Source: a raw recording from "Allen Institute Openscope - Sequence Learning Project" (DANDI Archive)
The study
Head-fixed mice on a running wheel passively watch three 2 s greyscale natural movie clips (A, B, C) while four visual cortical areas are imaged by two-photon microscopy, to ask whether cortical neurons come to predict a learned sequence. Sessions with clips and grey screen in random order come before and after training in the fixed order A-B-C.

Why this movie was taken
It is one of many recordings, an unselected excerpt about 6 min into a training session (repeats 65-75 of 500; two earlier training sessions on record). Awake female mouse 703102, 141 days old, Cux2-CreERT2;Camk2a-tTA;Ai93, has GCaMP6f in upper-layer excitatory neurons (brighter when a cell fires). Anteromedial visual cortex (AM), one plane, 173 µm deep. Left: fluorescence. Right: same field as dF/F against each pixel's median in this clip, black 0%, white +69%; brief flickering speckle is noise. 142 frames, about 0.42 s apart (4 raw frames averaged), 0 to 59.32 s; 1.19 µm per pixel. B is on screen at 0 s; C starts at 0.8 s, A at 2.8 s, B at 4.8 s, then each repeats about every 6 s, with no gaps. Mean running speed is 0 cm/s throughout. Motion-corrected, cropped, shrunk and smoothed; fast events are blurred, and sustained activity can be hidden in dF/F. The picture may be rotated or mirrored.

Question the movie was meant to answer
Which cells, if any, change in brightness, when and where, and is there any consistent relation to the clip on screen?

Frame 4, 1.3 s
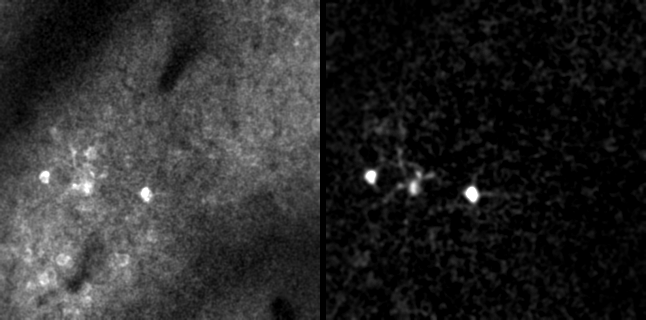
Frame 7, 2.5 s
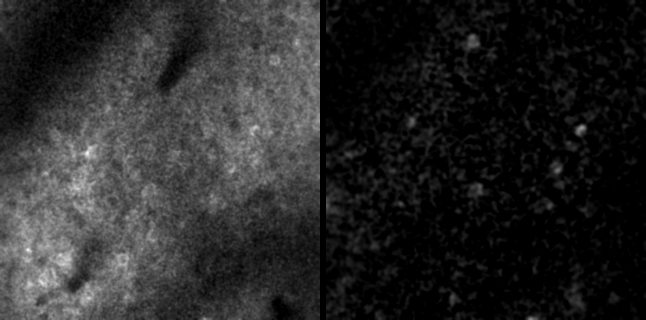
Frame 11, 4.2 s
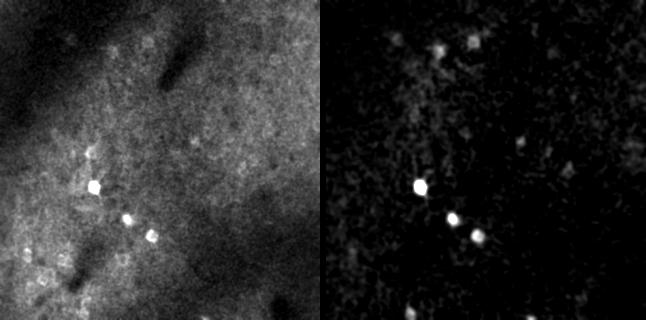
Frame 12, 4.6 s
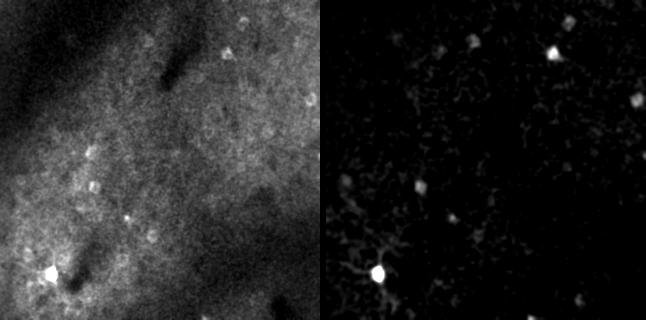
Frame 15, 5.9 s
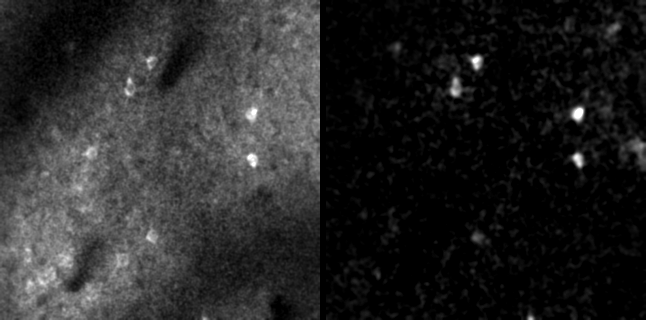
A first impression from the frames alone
Early-C and late-C neurons appear to trade off: when one fires, the other is weak or absent. Seen, as read from the notes and frames: the edge-side neuron fires near 1.3, 7.6, 19.8, 25.2 and 43.3 s. In those same repeats the late-C neuron is absent, absent, weak (20.2 s), barely responsive (26.5 s) and modest (44.2-44.6 s). In the five repeats without the edge-side neuron, the late-C neuron is past the display limit at 14.3 and 32.4 s, has lit dendrites at 38.3 s, and clearly responds at 50.5 and 56.4 s. The balance also drifts: four of the first five repeats have the early response, but only one of the last five. Inference: AM may take one of two response paths through the same clip, set by gaze, arousal, recurrent inhibition or a slow change of state. The background and notes treat the two as independent unreliable responses. This was found after the fact in ten repeats, and the late amplitudes are visual readings.

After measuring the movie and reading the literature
Two clip-C neurons' see-saw: suggestive but unproven
In ten repeats of one film clip, a brain cell that fires late tended to be dimmer when another cell had fired early, but it still responded in four of those five repeats, and ten repeats of one hand-picked pair cannot show that the two truly trade off.

What cannot be tested here comes first: the correlation over all 500 repeats, and pupil or gaze as its cause. The excerpt holds ten repeats of clip C, and one pair of cells chosen after viewing.

Two neurons in anteromedial visual cortex respond at different moments of the same 2 s clip. One, near the left edge, fires about 0.5-0.9 s into C; the other, about 1.5 s in. Both are compact cells with steady baselines and position.

The early cell fires in five of ten repeats, mostly in the first half. The late cell's dF/F peak is 1, 9, 32, 17 and 23% when the early cell fired and at least 69, at least 69, 46, 40 and 29% when it did not. The ordering the first reader saw is there, with one overlap; the correlation is -0.86 (left panel) or -0.80 (right panel). But the late cell is detectable in four of the five early-on repeats, so this is a graded difference, not a switch.

Does it show competition? The evidence splits. Among nine C-locked cells (36 pairs), this pair is the most negative, and shuffled repeats match it in 2.8% of runs by Pearson (1.4% for 28 pairs with different timing). It also survives trend removal, control for population activity and shuffling within halves. Against that, the same family test by rank gives 10%, or 50% for mean responses; without the first two repeats it gives 38% or more. Among all 120 clip-locked pairs, shuffling matches it in 9% of runs. Strongly negative pairs are not in excess here or in three other fixed-order movies.

The opening two repeats matter: about twice as many other cells were active, and the late cell was missing or weak exactly then. Arousal or gaze could do this; running was zero.

The display did not create the order, since both panels agree, but it clips the largest responses. Averaging four raw frames blurs timing and peaks. Taking ten of 500 repeats, starting in an active moment, could by itself produce such a correlation.

The two cells could not be identified in the mouse's two other sessions. No source paper was found. The nearest work opened, on repeated movies in V1, already describes well-timed, largely stochastic responses with unstable gain.

Seen: two response series and their negative correlation in ten repeats of one pair. Inferred: chance selection plus an active opening is likelier (about 60%) than a shared state (23%) or competition (12%).

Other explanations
1. A shared change of state (arousal, gaze or adaptation) raises the early cell and lowers the late cell. About 23%. For: 33-36 other ROIs active in repeats 1-2 against 16-27 later; this count against late response gives r = -0.76, against early response +0.56. Against: partial correlation survives that count (-0.80); running is 0 throughout. Pupil and gaze untested.

2. True competition: recurrent inhibition or two response paths through clip C. About 12%. For: graded correlation of -0.86; Pearson family p 0.014-0.036 among C pairs. Against: late cell responds in 4 of 5 early-on repeats; rank tests and tests without the first two repeats fail; no excess of negative pairs in 4 movies. No mechanism tested.

3. Artefact. About 5%. Display ceiling compresses large responses but cannot reverse order (right panel agrees). Four-frame averaging can change peak by sampling phase; summing over time, less sensitive to this, gives -0.79 but Spearman only -0.48. Focal shift: displacement at most 0.2 px, flat baselines, but template match dips in repeat 2.

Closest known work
Nearest opened: PMC8397750 (Xia et al. 2021; passages read): mouse V1 two-photon imaging of repeated natural movie clips. Same: sparse responses precise in time, largely stochastic from trial to trial, unstable in gain. Differs: V1, across weeks; no early/late pair trade-off in the passages read. What would be left as new is only a negative link between two responses about 1 s apart in AM, which is not established.

PMC4725109 (Schulz et al. 2015; passages read): noise correlations for 22,705 pairs in cat V1, including natural movies. Same: pairwise trial variability. Differs: anaesthetised cat, simultaneous counts; mean 0.03, weak negative tail.

PMC7012453 (passages read): mouse L2/3 single-trial variability predicted mainly by positively co-varying groups. Differs: no competing pair within a clip.

PMC11015011 (passages read): neurons inactivated while others are co-active ('offsembles'). Differs: simultaneous inactivation, not responses 1 s apart.

PMC9481246 (abstract only): behavioural state contributes to changing responses; relevant to rival 1.

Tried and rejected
- Extraction of 87 ROIs to ask how often such a pair arises by chance. A check's list of seven C-labelled cells used a different window rule; the C-only search found 9 (or 10 with a looser criterion, similar result).
- Time-summed responses: weaker rank correlation, vanishing by rank without the first two repeats.
- Circular shifts: true alignment is the most negative of 10, though 0.73 and 0.66 also occur.
- Registration to same-mouse movies: local match 0.50-0.68, no convincing same cells.
- First pair test failed on empty windows; rerun.
- My first draft labelled the finding 'artefact' and chance at 75%; both withdrawn after a check. 'Already known' refers to the best explanation (stochastic clip-locked responses), not to this pair, which is in no paper I opened.
- The other-movie tests could miss a rare competing pair: they show no general excess, not absence.

